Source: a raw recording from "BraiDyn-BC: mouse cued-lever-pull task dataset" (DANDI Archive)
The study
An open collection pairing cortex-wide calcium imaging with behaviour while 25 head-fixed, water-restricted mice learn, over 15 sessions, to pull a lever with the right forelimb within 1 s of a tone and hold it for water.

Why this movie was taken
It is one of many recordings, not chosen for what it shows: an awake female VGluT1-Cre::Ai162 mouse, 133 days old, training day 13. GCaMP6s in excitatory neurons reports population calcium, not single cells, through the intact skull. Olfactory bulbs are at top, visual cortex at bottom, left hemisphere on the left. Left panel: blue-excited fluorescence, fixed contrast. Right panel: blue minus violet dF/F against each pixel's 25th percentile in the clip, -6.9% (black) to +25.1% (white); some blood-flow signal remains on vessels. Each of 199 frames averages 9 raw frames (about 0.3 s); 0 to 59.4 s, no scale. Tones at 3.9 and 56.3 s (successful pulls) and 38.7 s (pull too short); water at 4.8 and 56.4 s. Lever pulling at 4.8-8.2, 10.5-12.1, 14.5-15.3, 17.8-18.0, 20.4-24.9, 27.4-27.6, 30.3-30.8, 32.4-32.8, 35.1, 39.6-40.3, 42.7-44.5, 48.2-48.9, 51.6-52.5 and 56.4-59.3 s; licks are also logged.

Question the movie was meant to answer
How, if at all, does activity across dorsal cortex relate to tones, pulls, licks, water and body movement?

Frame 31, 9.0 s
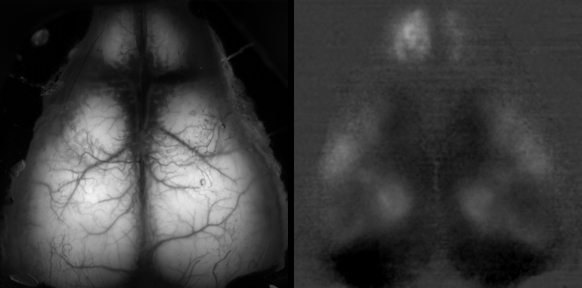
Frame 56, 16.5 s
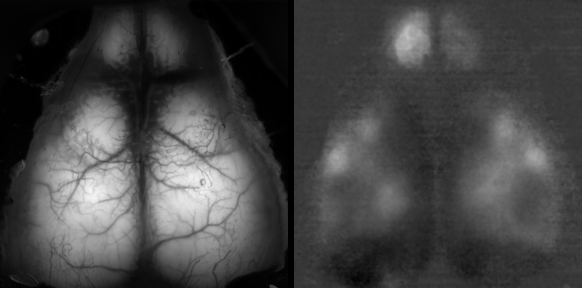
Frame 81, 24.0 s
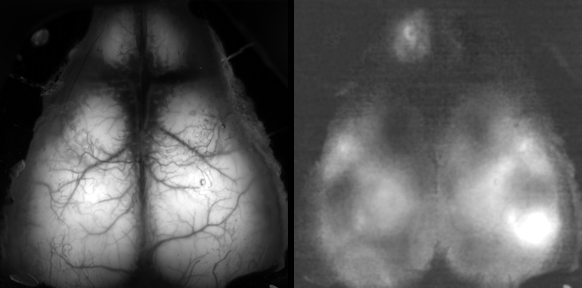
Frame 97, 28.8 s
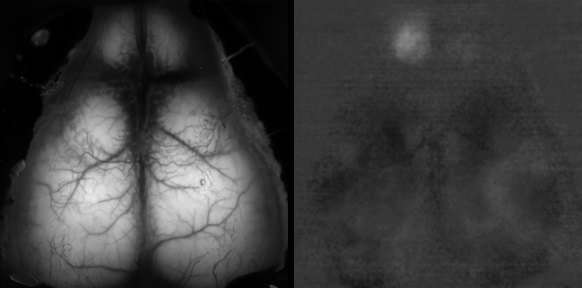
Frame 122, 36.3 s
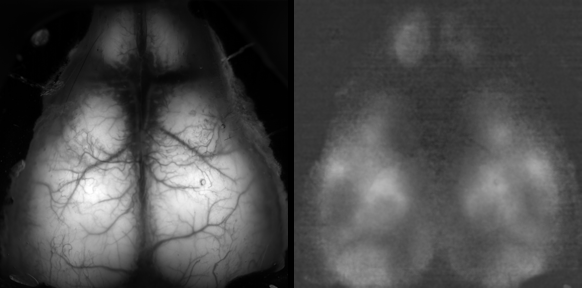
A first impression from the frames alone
Intense one-sided flare, probably caudal barrel field, late in a long self-paced pull. Seen: at 23.7 s a hook-shaped strip strengthens, by 24.0 s it is a compact focus that saturates the display, and by 25.2 s it has gone. It is among the strongest local signals in the clip, is strictly unilateral and matches no tone, lick or water. Vessels do not brighten with it. Known: whisker input is mainly crossed, and this area overlaps the right whisker map of this mouse. Inference: the left whiskers struck the paw, spout or holder, or local excitation escaped control. A brief interictal-like event is a less likely alternative worth excluding, since GCaMP lines can show such events.

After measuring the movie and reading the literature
One-sided whisker-cortex flash during a lever pull
Once in a minute, while a mouse was pulling a lever, a patch at the rear of what is probably its right whisker-touch cortex flared without its left twin for about one second; a brush against its unfilmed left whiskers is the simplest cause, but this was not tested.

What could not be tested comes first: there is no view of the left whiskers, no recorded violet trace, no 30 Hz onset and no electrical recording. The cause of this single event (1 in 1 of 3 clips of this mouse) is therefore inferred.

Seen: near 23.7 s a patch at the back edge of the right dim territory rises from 7% to 20%, peaks near 25%, and is back by 24.9-25.2 s, while the mirror site stays below 10%. Raw blue, which does not saturate, shows the same stationary patch, 35-38 px across and above half-maximum for about 0.9 s. Could processing have made it? Averaging nine raw frames blurs onset and may shorten or lower the peak, but cannot create a one-sided patch lasting several frames. Baseline choice and violet subtraction cannot either, since uncorrected blue shows it; inferred violet does not rise with it. Choosing one minute limits any statement of rate.

It is not unique in strength. An earlier left visual event in this clip is slightly more asymmetric (17.3 against 16.4), and day 7 of this mouse has a faster one-sided rise elsewhere.

Which area? In this clip, without the event and the global signal, the site follows the whisker patch (0.84 and 0.74 at 22 px toward it, about 0.2 at the same distance behind) and opposes visual cortex in both halves. Late responses to right-whisker stimulation, mirrored, lie 6-22 px away. Against this, the early whisker response lies 45-50 px anterior, the second whisker trial was nearly bilateral, one light trial raised the site to 10.9%, and the day-7 map discriminates poorly. I hold whisker cortex or its caudal border at about 80%.

Why? The first reader missed that 22-24 s is the strongest body-movement bin. Whisker input is mainly crossed (established knowledge), so a brush of the left whiskers is the simplest cause, about 55%. Contact was not seen. The proposed face-video check would not serve directly, as face and eye cameras film the right side. Interictal-like activity is about 5%: published events recur and are nearly always bilateral, and the authors report none.

It repeats in 0 of 5 other movies. Two of 3 other mice show comparable one-sided posterior events, but their maps are visual. The nearest work opened is the source paper, with lateralised whisker responses under anaesthesia; only an awake single example is left as new. Interest is low.

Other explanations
1. Lateral visual or visuotactile area seeing something with the left eye (about 17%). For: light trial 2 raised the site to 10.9% against 4.2% at the core whisker site; one-sided visual events occur in 2 of 3 other mice. Against: V1 does not flare at f80-82; seed map differs from those visual events.
2. Whisker-cortex activity without touch, such as one-sided whisking or local spontaneous excitation of normal kind (about 18%). Not excluded; whiskers not measured.
3. Interictal-like event (about 5%). For: abrupt, over 10% dF/F. Against: 1 event in 60 s, 0 of 2 other clips of the mouse at this site; published events recur at about 0.1-0.5 Hz and are nearly always bilateral; authors report none. Not strictly excluded.
4. Auditory (about 3%). No tone near 24 s; noise trial 1 left the site below the cortical median (1.8 against 5.4). Noise trial 2 lit it with a global wave (17.5%).
5. Artefact (about 2%). See full report.

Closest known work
Nearest opened: PMC12307678 (passages): same dataset; right-whisker stimulation lights left barrel field. Same: lateralised whisker-cortex signal. Differs: evoked, averaged, anaesthetised. What is left as new: only one awake, uncued example on the right.
PMC6510533 (opened, passages): ongoing activity is mostly bilateral, strongly so in S1; one-sided sensory responses add to it. Differs: visual stimuli.
PMC5604087 (opened, passages): large brief GCaMP events. Differs: recurrent, nearly always bilateral; Slc17a7-Cre;Ai95 0/7; Ai162 not seen in passages read.
PMC10731520 (opened, passages): widefield GCaMP6s with whisker contact between mice, posterior barrel area included. Differs: social contact, correlations.
PMC9671502 (opened, passages): self-initiated lever pulls, barrel area included. Differs: bilateral components, decoding before movement.
PMC5550430 (abstract only): drug-induced focal interictal events in V1.

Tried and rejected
Saturation as cause: rejected, raw blue shows it. Blood-flow subtraction as cause: rejected. Proximity as cause of the whisker-patch correlation: rejected in this clip by the equal-distance control, but that control is weak in the day-7 clip. Recurrence at the site: none in 2 clips. Flares in other mice as repeats: rejected, seed maps are visual. My automatic search for dim-patch minima first returned search-box corners; corrected in a check (right (199,239), left (196,42)). Millimetres not given: no scale.

